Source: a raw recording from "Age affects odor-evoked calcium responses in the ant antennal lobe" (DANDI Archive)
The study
The authors image calcium in the antennal lobe of living clonal raider ants (Ooceraea biroi) given general odorants or alarm pheromones, to ask whether odour coding differs between young, nurse-like ants (about two weeks old) and older, forager-like ants (about two months old).

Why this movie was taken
It is one of many recordings across ages, odours and concentrations, not chosen for what it shows. This 61-day-old worker was given 48% 4-methyl-3-heptanol, an alarm pheromone, triggered from 2.4 to 7.4 s. GCaMP6s in Orco-positive olfactory sensory neurons reports calcium in their axons in the glomeruli. Right antennal lobe, two-photon; up is lateral, right is anterior, though the picture may be rotated or mirrored. Top row: mean of 4 planes, 25-70 µm deep; bottom: 4 planes, 85-130 µm. Left: fluorescence. Right: dF/F against the first 3 volumes (dark grey none, brighter a rise, black a fall). 40 volumes, 1.21 s apart, 0-47.18 s; 0.385 µm per pixel. Planes were aligned in x and y only; depth motion and bleaching are uncorrected and can cause flicker, mottling or slow dimming. Glomeruli outside these planes are missed.

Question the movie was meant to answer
Does calcium in the sensory axons change around this odour in an older ant, and if so where, when and in which direction?

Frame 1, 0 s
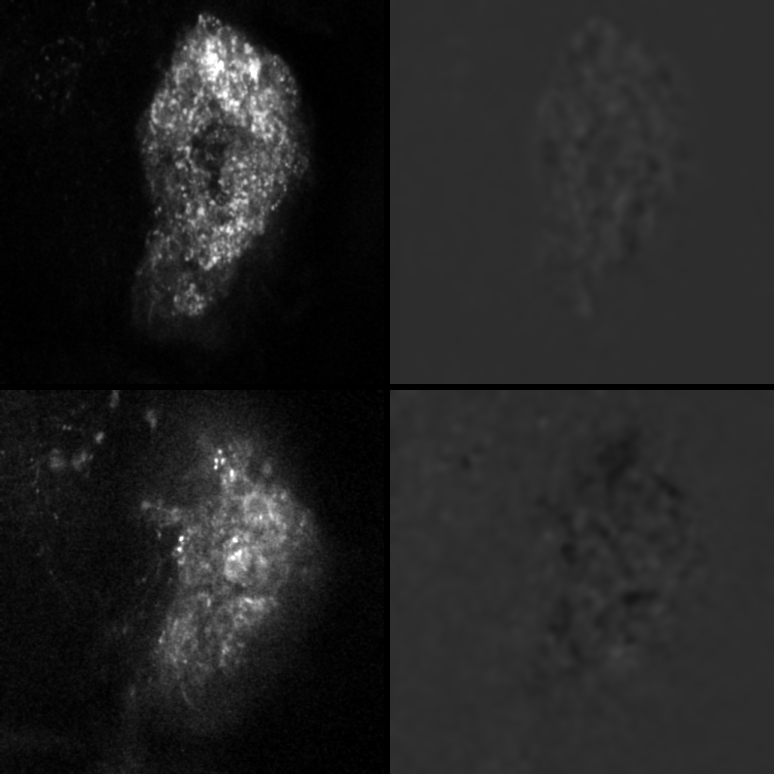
The antennal lobe is the ant's first olfactory relay, and here it sits at rest before the odour. Orco-positive sensory neurons in the antenna send axons into it. In insects generally, neurons carrying the same odorant receptor converge on one glomerulus, where they contact projection neurons and local interneurons. When an odorant opens the Orco-receptor channels, spikes invade the axon terminals, calcium enters and transmitter is released. GCaMP6s reports that presynaptic calcium only, so the lobe's output neurons are invisible here. Clonal raider ants have roughly 500 glomeruli, and earlier work found that alarm pheromones excite only a few of them. The pheromone at 2.4 s therefore tests whether a 61-day-old worker still gives such a focal response.

Resting fluorescence already outlines the innervation. Superficially, axon terminals form a dense, speckled neuropil around a darker core, probably a region with few labelled axons; deeper, rounded compartments with brighter rims suggest individual glomeruli whose terminals lie mostly at the periphery. This brightness mixes indicator expression with resting calcium, so it does not show activity. The dF/F maps are nearly flat, with faint mottling and no glomerulus-sized rise; this volume is part of its own baseline, so that is expected.

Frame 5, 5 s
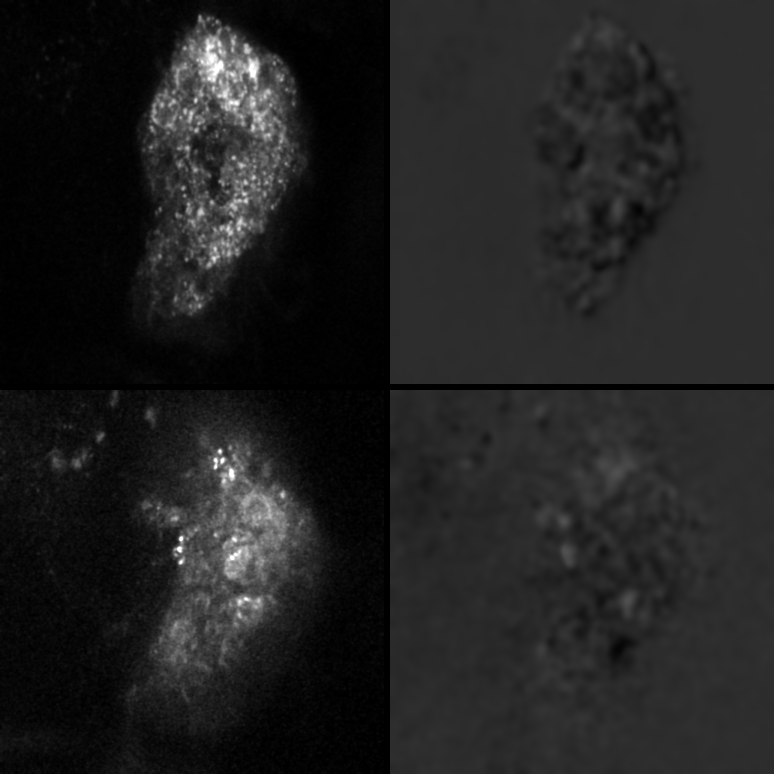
The sensory axons show no clear pheromone response yet, about 2.4 s after the trigger; delivery through the odour line may also lag. In the deeper glomeruli, small patches of dF/F rise have appeared near the lateral end, along the posterior edge and in one rounded compartment in the medial half, which now stands out in the raw fluorescence. On location and size alone, these could be calcium entering the terminals of a few receptor types.

The patches were nearly level in the first two volumes and rose by about 10-30% in the volume that overlaps the trigger. In another 4-methyl-3-heptanol trial in this ant the lateral and posterior patches rise in that same volume; in its propionic acid trial the lateral patch does not and the posterior ones barely change or fall. An early response is therefore possible. But the whole deep pattern also shifts slightly in these volumes, a fall sits beside the medial rise, and the superficial terminals show mixed, mostly downward mottling. Slow tissue movement in depth probably explains part of this, so a rise confined to fixed glomeruli would be better evidence. The falls do not establish inhibition.

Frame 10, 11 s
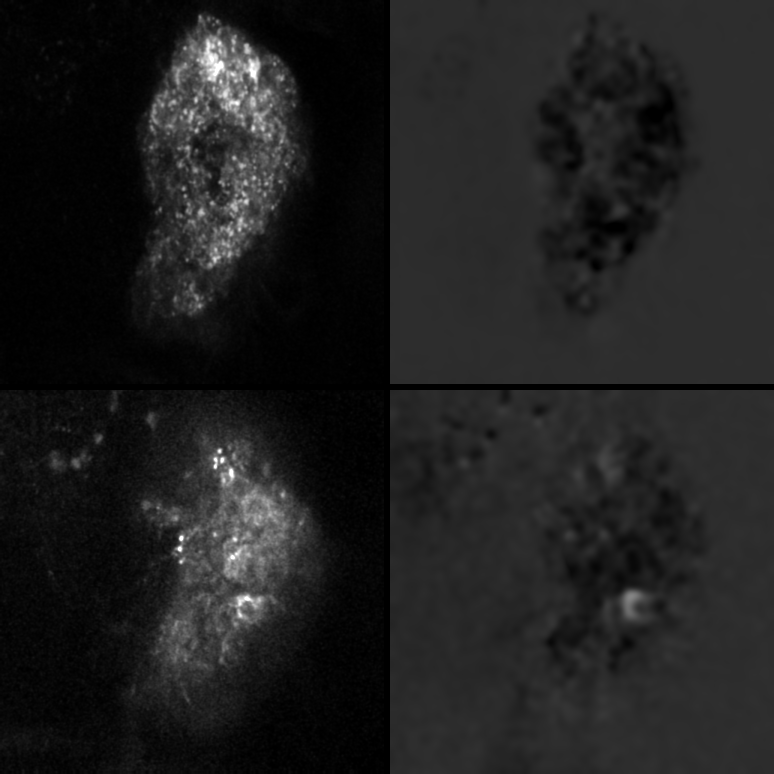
Sensory axons in one deep glomerulus, the medial compartment flagged earlier, now appear to be responding. Its weak rise changed little until about 7 s, climbed by 8 s and reached about 25% by 11 s, while the surrounding deep neuropil fell by about 8%. The rise forms an open ring, about 13 µm across, that matches the glomerulus's brightened rim in raw fluorescence, as expected if calcium enters terminals concentrated at the periphery. In another 4-methyl-3-heptanol trial in this ant the same glomerulus brightens over the same seconds, and more strongly; with propionic acid it does not. That makes odour-driven calcium much likelier than depth movement at this site, though movement may still contribute.

The strongest rise falls after the trigger ended at 7.4 s. Delayed arrival or lingering pheromone, plus slow GCaMP6s kinetics, could account for this; the frames cannot separate them.

The lateral and posterior patches hold until about 10 s, then drop together within one volume while the medial glomerulus keeps rising. That shared step probably reflects a small focal shift. Superficial dimming has become broad and deeper, and deep neuropil darkens too. Bleaching and depth drift probably explain much of this, since similar dimming occurs with propionic acid; it does not demonstrate inhibition.

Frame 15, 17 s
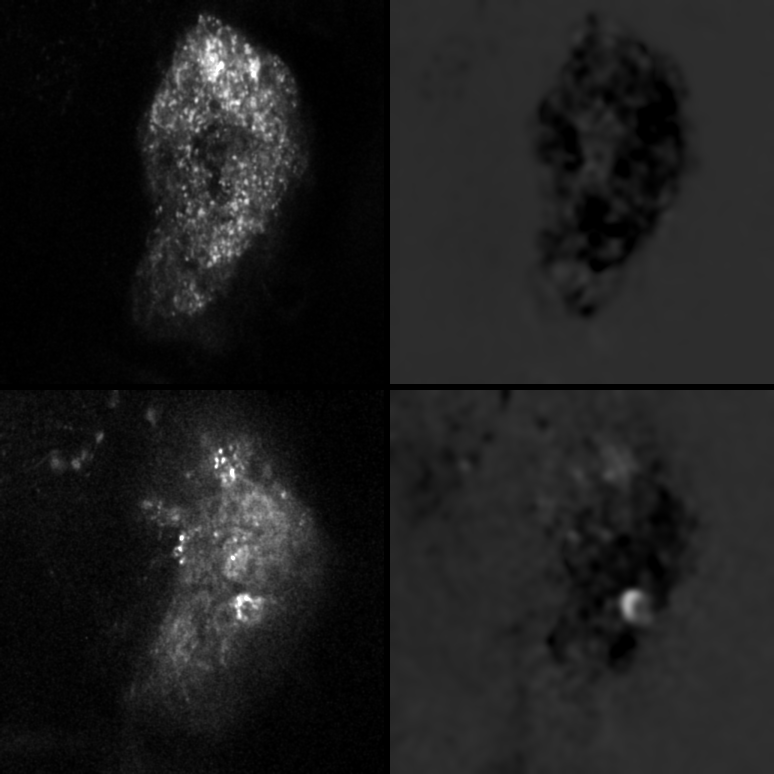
The terminals in the medial deep glomerulus have not returned towards rest; after a slight dip near 13 s they are still brightening. The rise of their rim reaches about 35% at 17 s, almost 10 s after the trigger ended, while the core of the glomerulus stays near its starting level. GCaMP6s usually decays within a few seconds, so indicator kinetics alone cannot explain this. Either calcium entry continues, perhaps because pheromone lingers or the receptor neurons keep firing, or something other than calcium contributes.

Depth drift remains a possible contributor to the pattern. The rise is now a crescent, strongest on the glomerulus's posterior and lateral sides, and a dark patch has deepened just medial to it while dimming spreads through both depths. In this ant's propionic acid trial a weak posterior crescent with a dark neighbour also appears at about this time, without any earlier ring, so drift could draw part of this shape. The rise here is several times larger relative to the surrounding neuropil, which still favours an added calcium response.

The lateral patch stays weakly raised while its surroundings darken. It does so in the other pheromone trial as well, so a weak second response cannot be excluded.

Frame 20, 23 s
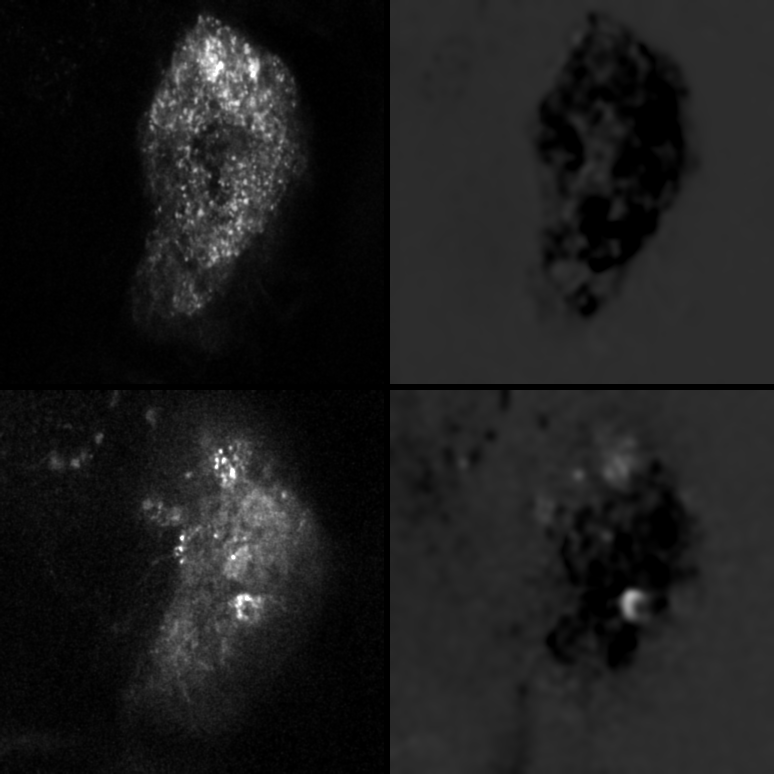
The receptor axons in the medial deep glomerulus reach their brightest near 18 s, when the rim stands almost 40% above its starting level, and still hold a raised signal of nearly 30% at 23 s, about 16 s after the trigger ended. The rise is now shrinking in area: the posterior and lateral rim stays bright while the interior and anterior side slip back, leaving a thinner crescent. This could be calcium slowly clearing from the terminals, with a residue where they are densest. It is not yet a clean fall, because the surrounding neuropil dims over the same seconds and would pull the glomerulus down with it. A lasting, lopsided rim also fits a small depth shift.

Across both depths the other axons keep losing fluorescence, gradually and with no recovery after the odour. That course suits bleaching or drift better than odour-locked inhibition. The lateral patch has strengthened slightly, with faint spots beside it. Growth this late is hard to tie to the pheromone, and a similar patch also emerges late with propionic acid, so terminals moving into focus probably contribute.

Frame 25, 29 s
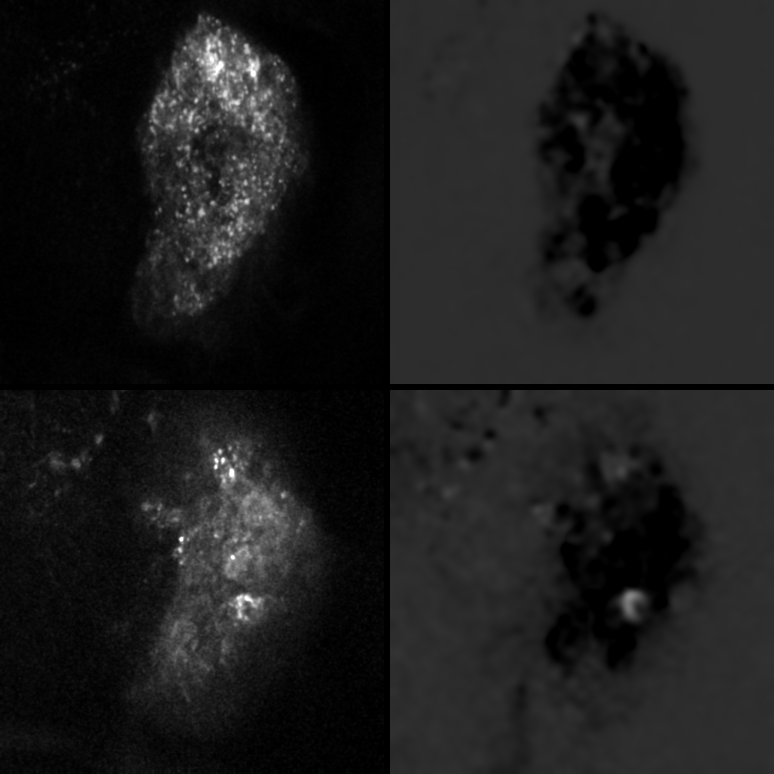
The receptor axons in the medial deep glomerulus still hold part of their raised signal at 29 s, almost 22 s after the trigger ended. The rise of the rim has fallen from nearly 30% at 23 s to under 20%, and most of that loss came in a single volume at 25 s. The lateral, posterolateral and medial parts of the rim each lost about a third of their rise, so the remaining crescent keeps much the same shape. A proportionate loss is what calcium clearing from all the terminals would give, but its abruptness is not.

The lateral patch, which had grown until 24 s, dropped in the same volume, as did terminals along the posterior edge. The deep pattern as a whole also became more like its starting state at that moment, which suggests that the tissue moved part of the way back in depth. Such a shared step, far from any odour switch, probably reflects movement, so focus had been adding to the brightness of both sites. Elsewhere the axons remain below baseline at both depths without recovering, so there is still no evidence for odour-locked inhibition.

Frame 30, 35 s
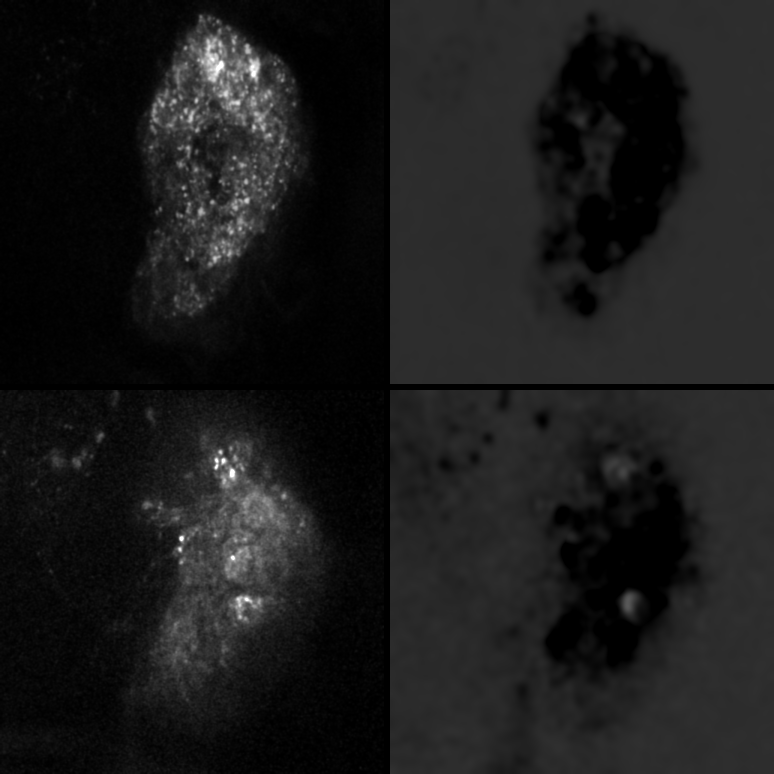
The receptor axons in the medial deep glomerulus lose most of their remaining rise, nearly 28 s after the trigger ended. The fall comes in two steps, one at 30 s and one at 34 s, with little change between them. Averaged around the rim, the glomerulus is now back near its starting fluorescence, but it still stands about a quarter above the neuropil around it, which has dimmed by a similar amount. The crescent has dimmed mainly at its lateral end, leaving the posterior side relatively stronger. The onset took only a few seconds, so this long tail probably combines lingering calcium or slow pheromone clearance with bleaching and small focal shifts; the abrupt steps point to movement.

The lateral patch hardly changes over these seconds while the medial glomerulus weakens, so the two no longer change together as they did at 25 s. This makes one shared movement too simple, although tissue tilt could affect them differently, and fading calcium in the medial terminals alone would fit too. The remaining axons stay below baseline at both depths, with no sign of recovery.

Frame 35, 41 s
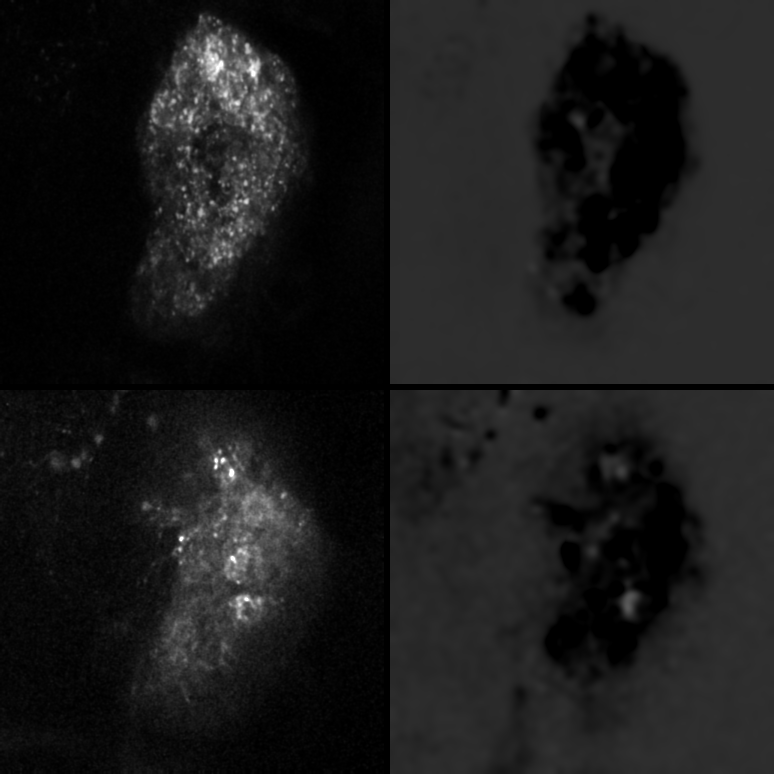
The deep axons shift as a group in this interval, and the likeliest cause is tissue movement rather than a new sensory response. From about 38 s small spots in the middle of the deep neuropil come back towards baseline and stay lighter to 41 s. At 40-41 s a dark streak lengthens at the posterior edge and the scattered puncta beyond it change pattern. In raw fluorescence, a punctum sharpens between the responding glomerulus and its lateral neighbour. Opposite changes at many sites, more than 30 s after the trigger ended, fit terminals moving through the focal planes, not odour-driven calcium.

The medial glomerulus keeps its posterior crescent. It brightens for one volume at 39 s, together with the lateral patch and the posterior-edge terminals, then settles back by 40-41 s to about where it stood at 35 s. A one-volume rise shared by distant sites is probably a focal flicker, so calcium in these terminals shows no net change that the movie can resolve. Most other axons remain below baseline, so the partial lightening in the centre is not convincing recovery from inhibition.

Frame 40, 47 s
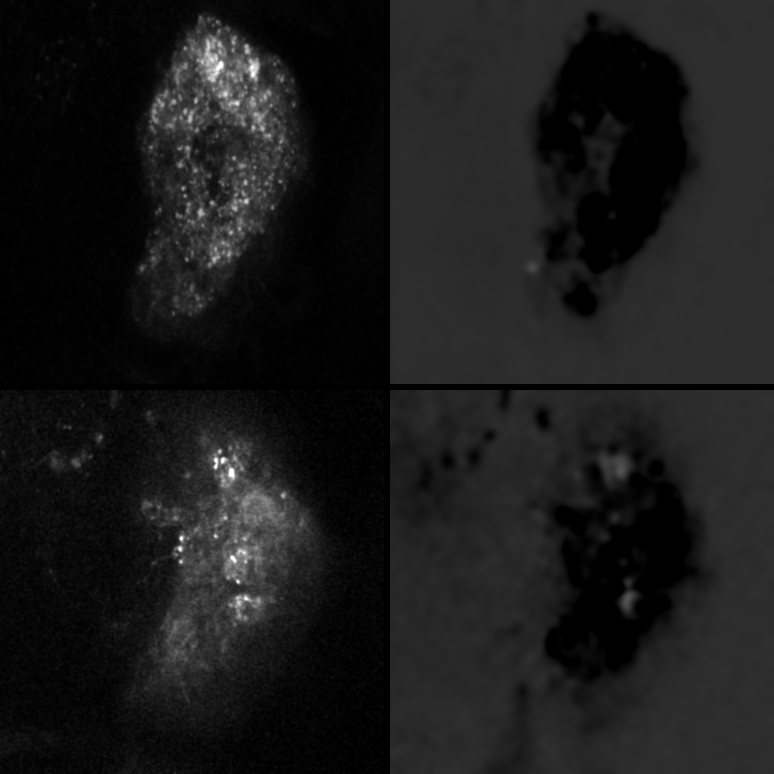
The receptor axons in the medial deep glomerulus keep only a thin posterior crescent above rest when the recording ends, almost 40 s after the trigger. Averaged around its rim the glomerulus is now about 10% below its starting fluorescence, yet still about a fifth above the dimmed neuropil. The crescent thins and dims to about 45 s, then partly brightens by 47 s. Calcium clearance alone would not restore it, so shifting focus probably shapes this late signal.

Other terminals also change without following the odour. The central deep puncta that lightened by 41 s partly darken again, the lateral patch brightens early and stays raised, and a small spot grows on the superficial posterior edge, toward the medial end. These mixed changes fit continuing tissue movement better than new sensory input.

For this older ant, one deep glomerulus rising from about 8 s and peaking near 18 s is good evidence for focal alarm-pheromone coding: it rises again in another trial of this pheromone in the same ant, and not over those seconds with propionic acid. The lateral patch is a weaker, unresolved second candidate. The late residue is much less secure, because focus alone leaves a faint crescent there with propionic acid. The widespread, unrecovered dimming gives no good evidence of inhibition, and glomeruli outside these planes remain untested.

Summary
Orco-positive sensory neurons carry odour signals from the antenna to the antennal lobe. In insects generally, axons sharing a receptor converge on one glomerulus, so a pheromone can be encoded by which glomeruli receive calcium-driven transmitter release. GCaMP6s reports only the calcium in these axon terminals.

At 0 s the terminals were at rest, and around 5 s the deep lobe showed only weak, ambiguous patches. From about 8 s, terminals in one deep medial glomerulus brightened as an open ring, reaching about 25% above rest at 11 s and almost 40% near 18 s. The rise narrowed to a posterior crescent, then fell in steps at 25, 30 and 34 s, bringing the rim's average back near its starting level. A thin crescent flickered on to the end.

Most other axons dimmed progressively and did not recover: superficial ones from the first volumes, before any odour, and deep ones from about 5 s, by roughly a third and a quarter at 47 s. A weak lateral patch rose early and wavered, and from 38 s many deep sites shifted in opposite directions. Bleaching and depth movement probably shaped much of this later behaviour.

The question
Yes for one deep medial glomerulus, where calcium very probably rose in the sensory axons; no superficial glomerulus showed a convincing response. The 11 and 18 s frames are the best evidence: the ring of terminals is bright in both fluorescence and dF/F, and was absent from the flat map at 0 s. In another trial of this pheromone in the same ant the same glomerulus rose over the same seconds, about 75% relative to its surroundings, whereas with propionic acid it did not. The climb began near the end of the 2.4-7.4 s trigger, so odour delivery lag is possible.

A lateral patch is a possible second site. It rose in the volume overlapping the trigger in both pheromone trials, and only late with propionic acid, but its steps also follow focus.

The 35 and 47 s frames do not prove lasting calcium, because the signal is lopsided and falls in steps, some of them shared with distant sites. Widespread falls do not establish inhibition: the lobe also dims with propionic acid. This recording without a young ant cannot show an age effect, and other depths remain untested.

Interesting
1. The responding terminals form a shell, about 13 µm across, around a core that did not rise (11 and 18 s). Sensory input may be confined to the glomerular rim, with other neurites in the core. I am fairly confident of the shell, less so of its meaning. Co-labelling sensory axons, projection neurons and synapses would test it.

2. The glomerulus keeps brightening for about 10 s after the trigger and is still clearly raised at 23 s; in the other pheromone trial it stays high to about 30 s. Receptor neurons might keep firing, prolonging an alarm signal, but lingering odour could explain it. Confidence in calcium outlasting the trigger is moderate to about 23 s and low after 30 s, since focus alone leaves a weak crescent there with propionic acid. Antennal recordings with measured odour clearance, plus imaging with a calcium-independent reference and depth correction, would separate these.

3. Dimming is slightly uneven: superficial axons on the anterior side fall by about 37% and posterior ones by about 30% by 47 s. This could reflect presynaptic inhibition, but bleaching, tilt or different baseline brightness is likelier; with propionic acid the bias reverses. Confidence in inhibition is very low. No-odour and solvent trials, then GABA-receptor blockade if an odour-dependent fall remains, would test it.

